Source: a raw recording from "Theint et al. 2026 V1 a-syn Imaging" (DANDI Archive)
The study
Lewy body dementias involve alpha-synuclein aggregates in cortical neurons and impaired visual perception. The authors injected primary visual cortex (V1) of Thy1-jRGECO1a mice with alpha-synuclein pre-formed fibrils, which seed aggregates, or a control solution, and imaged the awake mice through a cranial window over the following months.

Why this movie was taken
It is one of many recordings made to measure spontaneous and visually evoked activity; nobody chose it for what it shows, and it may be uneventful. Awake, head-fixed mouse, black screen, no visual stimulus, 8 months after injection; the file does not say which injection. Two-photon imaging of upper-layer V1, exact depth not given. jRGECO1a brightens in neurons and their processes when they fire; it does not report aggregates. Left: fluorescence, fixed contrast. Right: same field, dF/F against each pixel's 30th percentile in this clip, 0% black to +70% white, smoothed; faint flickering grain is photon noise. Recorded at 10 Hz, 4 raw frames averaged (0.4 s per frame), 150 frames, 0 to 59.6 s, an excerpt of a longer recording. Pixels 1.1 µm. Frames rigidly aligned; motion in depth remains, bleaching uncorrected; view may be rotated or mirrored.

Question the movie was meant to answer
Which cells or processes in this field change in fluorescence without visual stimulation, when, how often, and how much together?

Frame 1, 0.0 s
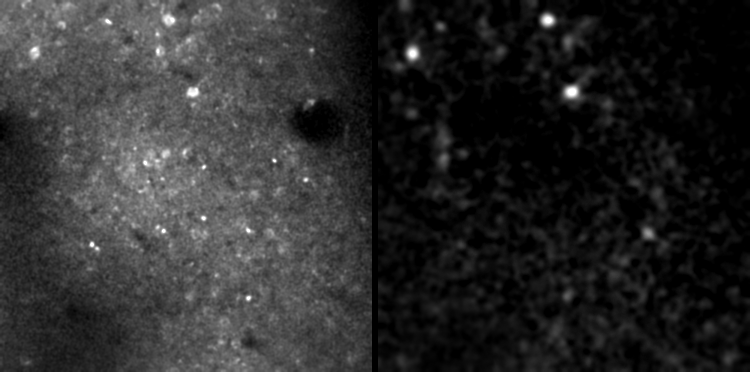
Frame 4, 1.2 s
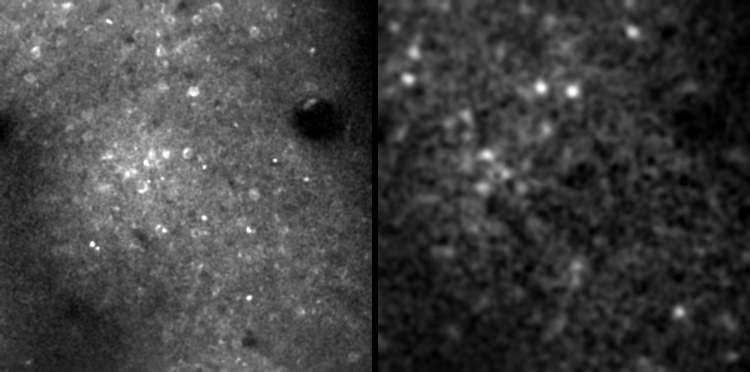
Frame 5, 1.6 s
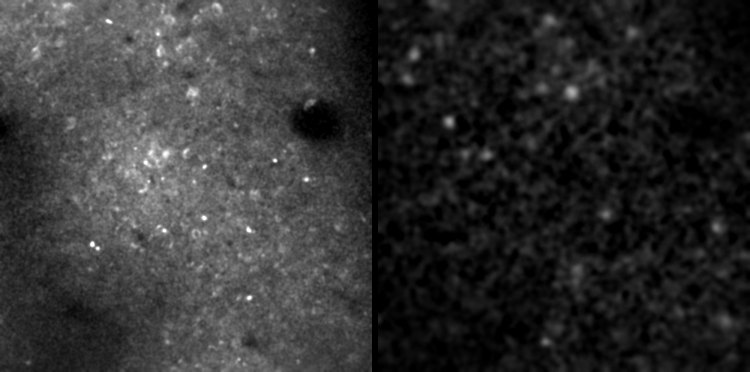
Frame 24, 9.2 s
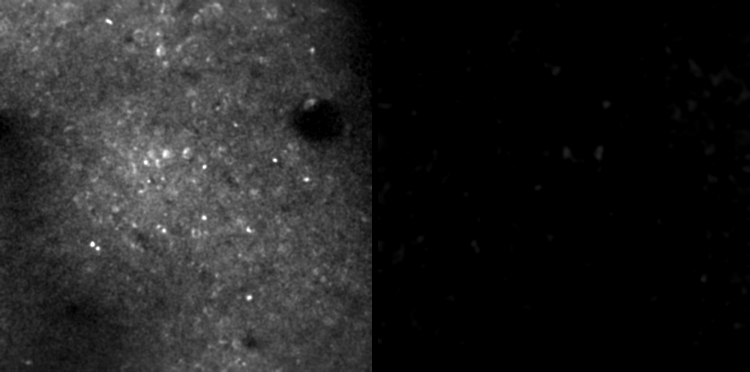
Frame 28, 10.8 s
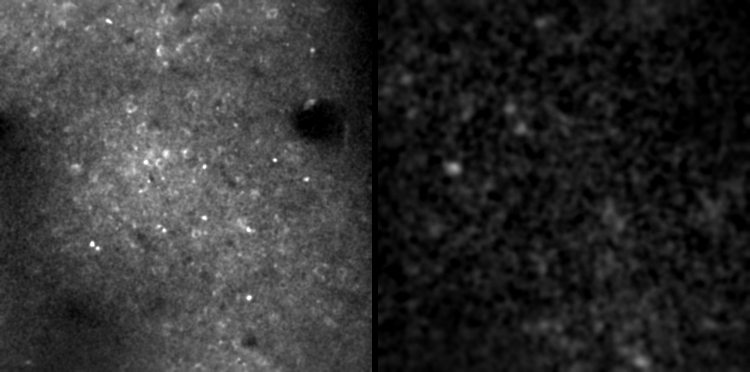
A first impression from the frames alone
The neuron firing in the deepest trough appears to be the one that opened the clip, and it recurs in quiet moments. The notes treat these as separate cells, but the sheets show a soma at the same place at 0.0, 1.2 and 1.6 s, again at 4.8 s with a short process while the field is nearly dark, and faintly at 45.6 and 47.6 s. It is the brightest spot in the quiet field at 49.2 s and leaves a trace in the blank field at 52.4 s. The notes add strong firing with a dendrite at 48.4-48.8 s, when neuropil was lowest. It also fires during the high-neuropil event at 1.2 s, so it is not purely opposed to the population. A repeat soloist in troughs could be a weakly coupled neuron, a cell with private input, or an intrinsically excitable or unhealthy cell; these are guesses. Most of its absence overlaps the shifted focal plane, so its true rate is unknown.

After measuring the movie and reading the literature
One neuron fires twice, once in a lull
The nerve cell that opens the clip fires again about 47 seconds later and, unlike other comparably active cells, keeps firing while its neighbours are quietest, but it also fires at the field's busiest moment and is silent in five of nine lulls, so one minute does not show that it prefers quiet.

The test that would settle the claim, the same neuron over the rest of its recording, cannot be run here, and within this minute the evidence for a preference for quiet is mixed. The neuron was below threshold in five of nine lulls. It was bright at 1.2 s, the field's brightest moment.

What is seen is one neuron above the central cluster that fires strongly as the clip opens, falls silent for over half a minute, and returns. The identity is secure: change images of the main late frames match the opening burst at 0.90-0.97, while silent frames average -0.23, and the same process shows at its upper right. The silence is not mainly a focus effect, as the first reader feared: most of it precedes the drift, and resting contrast does not change. A smaller event at 56.4 s falls outside any lull.

The late bout's sharpest rise falls on the two lowest frames of the field, 48.4 and 48.8 s. All four lulls in which the neuron is active lie inside its two bouts, so there are few independent events. Shifting its trace in time gives p = 0.16 for extra signal in lulls; other cut-offs range from 0.04 to 0.19. Its inverse relation to the field appears only as neuropil is subtracted, going from r = +0.04 to -0.21.

One result goes against calling it merely ordinary. Of 27 comparably active cells in six movies, it alone is not depleted during lulls, with 1.76 times its overall rate against 0.59 or less in the rest. That supports unusually weak coupling to the local population. It does not by itself show attraction to quiet, since a cell indifferent to the field can overlap lulls by chance in two bouts.

Processing could not plausibly have made the bursts: 16 other active sites within 60 px stay at or below 0.16 in the burst frames checked. It could affect their reading. Averaging four raw frames limits order to 0.4 s, clipping hides the opening peak, the clip cuts off that bout's onset, and a 60 s excerpt leaves two bouts.

No other movie was shown to contain this field, so recurrence of this neuron is untested. Weakly coupled 'soloists' are established, most closely in the ON/OFF study of macaque visual cortex, and are cited for mouse V1 pyramidal cells. What remains is a single suggestive example. Cause, cell type and any link to disease are untested: the injection is not stated, and the source paper could not be opened.

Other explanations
1. Real preference for troughs, or inverse tuning to field state. For: 1 of 27 active-matched cells; the sharpest late rise falls on the two lowest frames. Against: silent in 5 of 9 troughs, fires at the field peak, shift tests and raw correlation. Decisive test not possible here: the rest of the 3000-frame recording is not available. About 15%.

2. Motion in depth or rigid re-alignment creating the events. For: correlation with the focus proxy is 0.26. Against: lit process, stable resting contrast, and 16 other active sites within 60 px at most 0.16 in frames 1, 2 and 123. About 2% for the bursts; it may contribute to the slow 40-45 s rise (mean 0.05-0.17).

3. Neuropil over-subtraction. It explains the negative correlation, and three other apparently inverse cells have raw correlations of +0.37, +0.62 and +0.64. It does not explain the bursts, which are plain in the raw trace.

4. Two cells mistaken for one. Against: footprint match 0.86-0.97. Under 2%.

5. Hyperexcitable or diseased cell. Untested: injection unknown, no aggregate or cell-type marker. About 5%.

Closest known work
PMC13171287 (opened at matching passages; nearest): macaque V1/V4. Same: a continuum from 'chorister' to weakly coupled 'soloist' neurons, related to ON/OFF population states; coupling similar in spontaneous and driven activity. Differs: spikes, many trials, monkeys. Left as new: one example in mouse upper-layer V1, without proof of preference.

PMC6557841 (opened at matching passages): two-photon, superficial mouse V1; diverse coupling of pyramidal cells including soloists is cited. Differs: identified cell types.

PMC8643497 (opened at matching passages): awake two-photon imaging 9 months after alpha-synuclein fibrils; more frequent and larger transients, stationary pairwise correlation unchanged. Differs: S1, striatal injection, known groups, population statistics.

PMC4449271: tried, not in the open collection; recalled as Okun et al. 2015, a lead only. PMC7616379: abstract only; most barrel cortex neurons silent during a task.

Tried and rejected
- Lulls as light or focus changes only: static puncta dip slightly with the field, but most are display-clipped, so that share is undetermined. The fraction of active cells follows field brightness (r = 0.76), so lulls are largely neural (inference).
- Frame 139 as this cell: rejected, change-image correlation -0.32.
- Only cell active at 48.8 s: rejected, a cell at (196,234) reaches 0.36 and three weaker ones pass threshold.
- A group of trough-preferring cells: the three next best follow the field in raw signal.
- Process signal as independent evidence: weak; correlation 0.50 with the soma, with about 3 SD also outside the main peaks.
- Finding the same field elsewhere: best match 0.19-0.25 against 0.99 for a shifted and rotated self-control; sub-patches disagree on offset. The control is within one movie, so it does not prove sensitivity across months or depths.

